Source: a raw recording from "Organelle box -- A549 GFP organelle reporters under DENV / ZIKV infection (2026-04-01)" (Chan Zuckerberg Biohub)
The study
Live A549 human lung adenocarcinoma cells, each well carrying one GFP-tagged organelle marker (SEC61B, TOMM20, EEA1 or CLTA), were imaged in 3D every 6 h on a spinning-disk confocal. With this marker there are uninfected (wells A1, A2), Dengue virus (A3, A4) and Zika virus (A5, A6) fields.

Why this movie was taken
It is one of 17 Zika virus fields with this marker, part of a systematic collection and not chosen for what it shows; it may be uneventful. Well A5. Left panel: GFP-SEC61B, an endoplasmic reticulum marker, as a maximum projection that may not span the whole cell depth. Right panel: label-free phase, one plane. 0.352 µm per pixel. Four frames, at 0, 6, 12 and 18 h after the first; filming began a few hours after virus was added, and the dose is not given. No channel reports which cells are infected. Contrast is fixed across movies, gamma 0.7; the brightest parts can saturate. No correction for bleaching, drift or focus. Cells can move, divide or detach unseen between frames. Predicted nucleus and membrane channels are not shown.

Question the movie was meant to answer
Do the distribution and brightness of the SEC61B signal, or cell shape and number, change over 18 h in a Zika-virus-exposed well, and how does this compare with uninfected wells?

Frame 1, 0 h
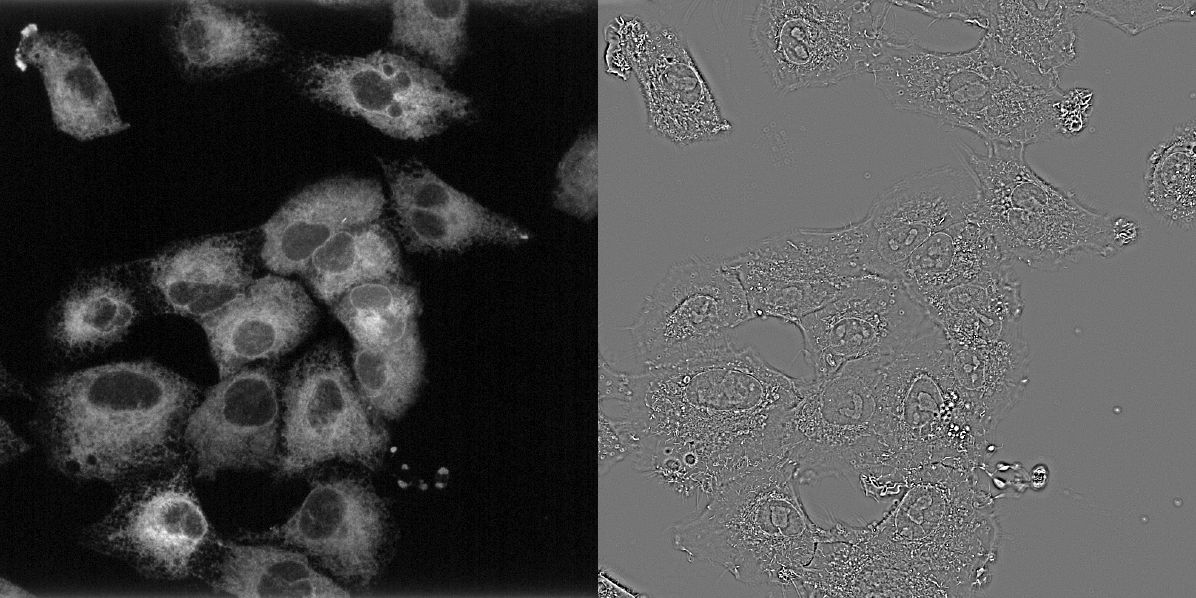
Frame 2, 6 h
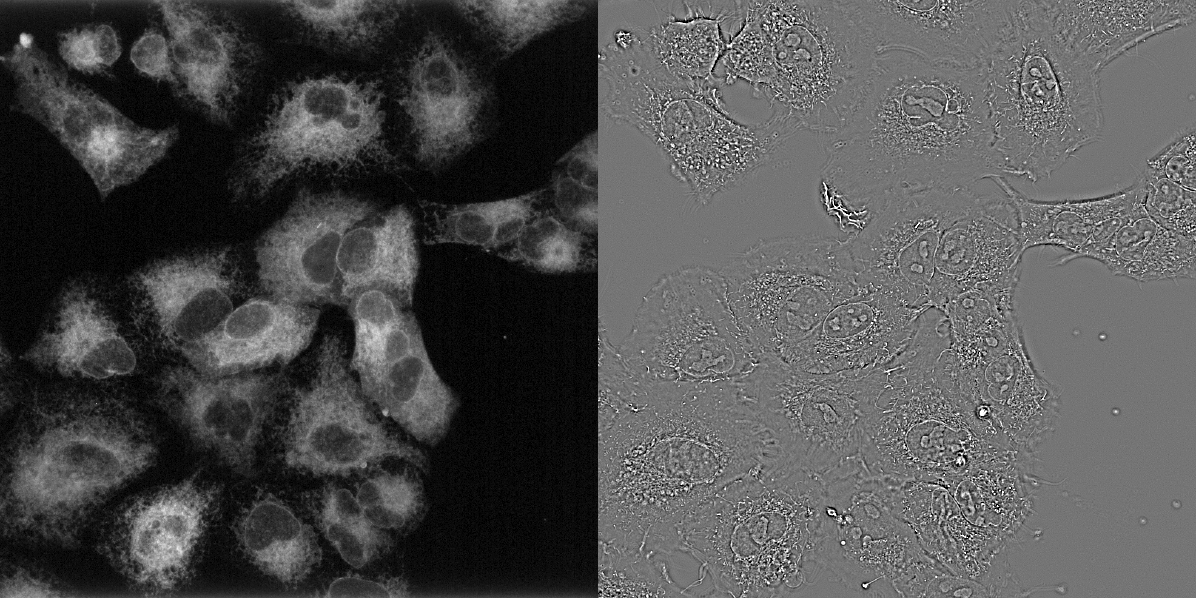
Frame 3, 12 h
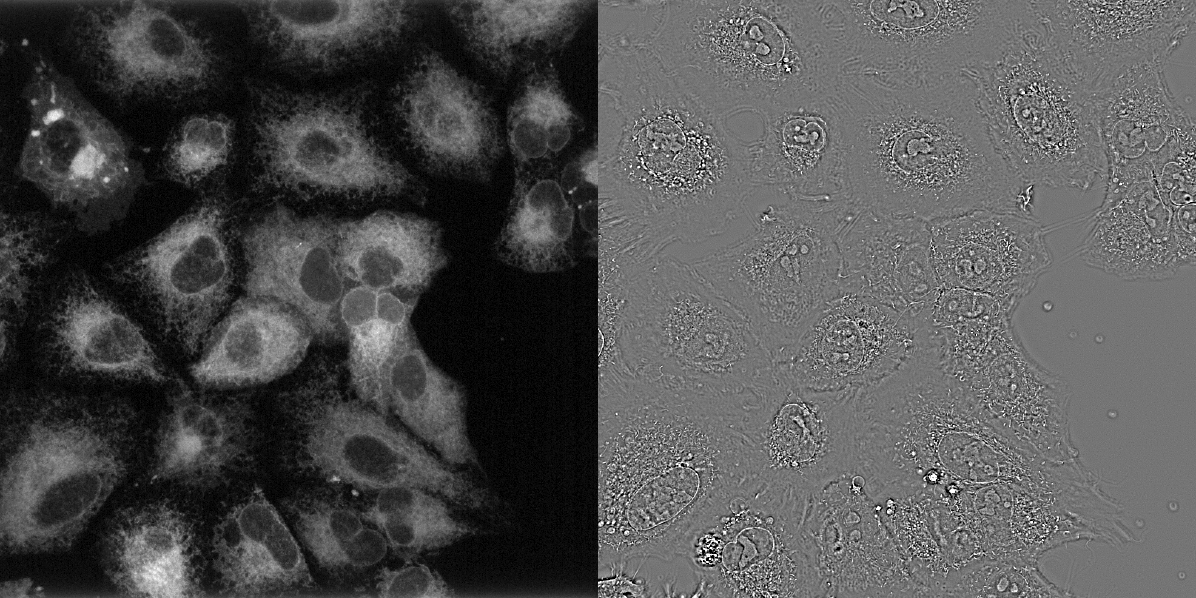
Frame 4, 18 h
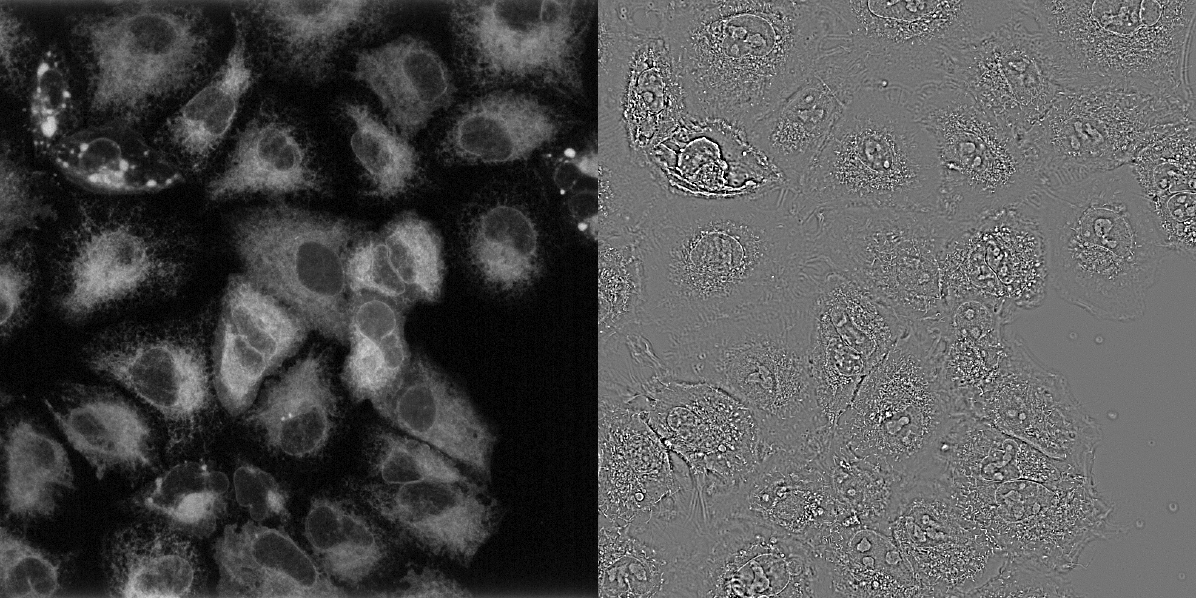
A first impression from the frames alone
ER seems to pass from a diffuse juxtanuclear patch, to one compact mass, to many separate globular bodies. The frames show a soft patch at 6 h, a dense mass with small satellites at 12 h, and two neighbouring cells with many compact bodies at 18 h. In other work, Zika-infected cells gather scattered ER clusters into one perinuclear compartment. Here the apparent order is reversed: consolidation comes first and many bodies later. The mass may fragment, may be shared out at a division, or the many-body state may belong to a different cell. If one cell really follows this order, it would suggest a late stage in which the compartment breaks up or ER stress whorls multiply. Cell identity across 6 h gaps is inferred.

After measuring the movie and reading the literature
Zika-well cells: one ER clump, sometimes later several
In three image fields from wells given Zika virus, bright clumps of endoplasmic reticulum appeared in some cells, but only one of five cells or cell pairs followed gave a clean picture of one clump turning into many, and six-hour gaps leave breakup itself untested.

Two tests the claim needs could not be run: tracking the same cell within the 6 h gaps, and marking infection. Breakup is therefore untested; what follows is about snapshots.

Seen. In the upper-left cell of this A5 movie, SEC61B passes from a soft patch beside the nucleus (6 h) to a dense mass that already has a second large body and six small ones (12 h), and at 18 h two touching cells each hold a main mass and many globules. The largest body falls from 67% to 42% of body area at constant total, 1158 and 1169 px. A second detector gives a smaller fall (0.53 to 0.41) and, at one threshold, no rise in number (17, 18). The first reader's sequence is graded rather than three distinct states.

Repeats. Bodies increase in 3 of 3 Zika fields and 0 of 2 uninfected fields. The one Dengue field also gains them, 39 of 40 being large at 12 h and 35 of 39 at 18 h. Of five cells or pairs followed from 12 to 18 h, one is a clean mass-then-many case (ZIKV2_5 cell a: largest fraction 0.88 to 0.43, total area within about 11%), two have the same direction but uncertain identity, one does not change, and one looks reversed, a ring of globules followed by a single mass, though its measured largest fraction does not confirm that. The reversed order is not a rule.

Inferred. ER condensation driven by Zika is likely, given the controls and known biology. For the later many-body state I cannot choose firmly between breakup, new clusters around a surviving mass, sharing at division and ER vesiculation in a dying cell. One nucleus at 12 h and two smaller at 18 h fit division in the A5 pair; a newcomer from the nearby edge is not excluded. The most globular cell seen is round and refractile in phase. A maximum projection could also merge or split outlines and alter counts, but hardly produce the widely spaced globules.

Known work. PMC10754076 shows clusters merging into perinuclear Zika compartments live in HeLa, division being 'rarely recorded'. PMC8026990 shows separate Sec61beta whorls emerging from a condensed area under ER stress, without virus. What is left as new is one clean cell suggesting breakup in A549. The archive record reports nothing on this, and my six searches found no report of late breakup.

Verdict: a virus-well ER phenotype of a known kind, with a weak hint of late breakup. Imaging every few minutes in 3D with an infection reporter would decide.

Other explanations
Probabilities are judgements and may overlap.
1. New peripheral clusters form while the central mass persists or shrinks (about 30%). For: satellites at 12 h and a dominant mass at 18 h in the A5 focal cells. Against: near-constant total body area with a smaller largest body.
2. Division shares the mass (about 25% for the A5 pair). For: two adjacent altered cells with smaller nuclei. Against: no mitosis caught; not needed for ZIKV2_5 cell a.
3. A different cell entered (about 30% for the upper A5 cell, about 10% for both).
4. Dying or rounding cell vesiculates its ER (about 35%). For: the most complete many-globule cell (ZIKV2_5, 18 h) is round and refractile; the lower A5 cell has a high-contrast, retracted-looking outline. Against: ZIKV2_5 cell a is flat. No death marker, so untested.
5. ER-stress whorls (about 15%): carry GFP-Sec61beta in published work; not distinguishable here.
6. Reporter aggregation without virus (<5%): 0 of 2 uninfected fields show the rise.
7. Projection: a maximum projection cannot show whether bodies are separate or lobes of one structure, and cell rounding or a changed depth could split or merge outlines. It is unlikely to make the widely spaced globules (5%), but could account for part of the change in number and largest fraction (20%). Saturation or display scaling: under 3%.

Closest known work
Nearest: PMC10754076 (opened in passages): live SIM of ZIKV-infected HeLa with an ER marker; multiple clusters grow, merge and converge on perinuclear compartments between about 16 and 28 hpi; 'division event of RCs has been rarely recorded'; Dengue also uses perinuclear compartments. Same: clusters plus a central mass. Differs: 1 clean cell here looks reversed. Left as new: only that possible reversal, not established.
PMC8026990 (opened in passages): under ER stress GFP-Sec61beta first condenses in an area from which whorls emerge, about 3 per cell; no virus. Precedent for condensed area first, separate bodies later.
PMC7708840 (opened in passages): Sec61beta-GFP forms a dense central crescent with dsRNA in fixed U87 at 48 h; no order.
PMC13517270 (opened in passages): toroidal or spherical Zika compartment, strain-dependent; no breakup in passages read.
PMC9640912 (opened in passages): live Dengue, perinuclear ER signal rises; no breakup in passages read.
PMC11915877 (not opened, abstract only): JEV NS1 concentrates ER near the nucleus.

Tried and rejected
A check printed nothing; rerun with explicit paths. A fixed threshold/top-hat did not separate Zika from uninfected cleanly (Zika small objects 76-172, uninfected 42-127) and was dropped. The local-contrast detector separates them by 18 h but has false positives: in the main movie at 0 h it outlines a bright normal cell and debris (1980 px, more than the 1529 px at 12 h), and in uninfected2_4 at 0 h it gives 989 px; so total area per field in this movie is not monotonic (1980/239/1529/2543) and does not by itself support the claim. Windows in a check include parts of neighbours. For ZIKV2_8 cell c the eye sees globules gathering into one mass, but the measured largest fraction does not confirm it (0.75-0.80 to 0.61; number 6-8 to 5); a neighbour may be inside the 18 h window, so this counterexample is by eye. ZIKV2_5 cell b (1443-1927 to about 560 px, nine globules in a round cell) was not accepted as the same cell. Cells were chosen by eye, not blind. Folder other9, which I did not open, appears in a check and is unused. Dengue is one field, so no Zika/Dengue difference is claimed.

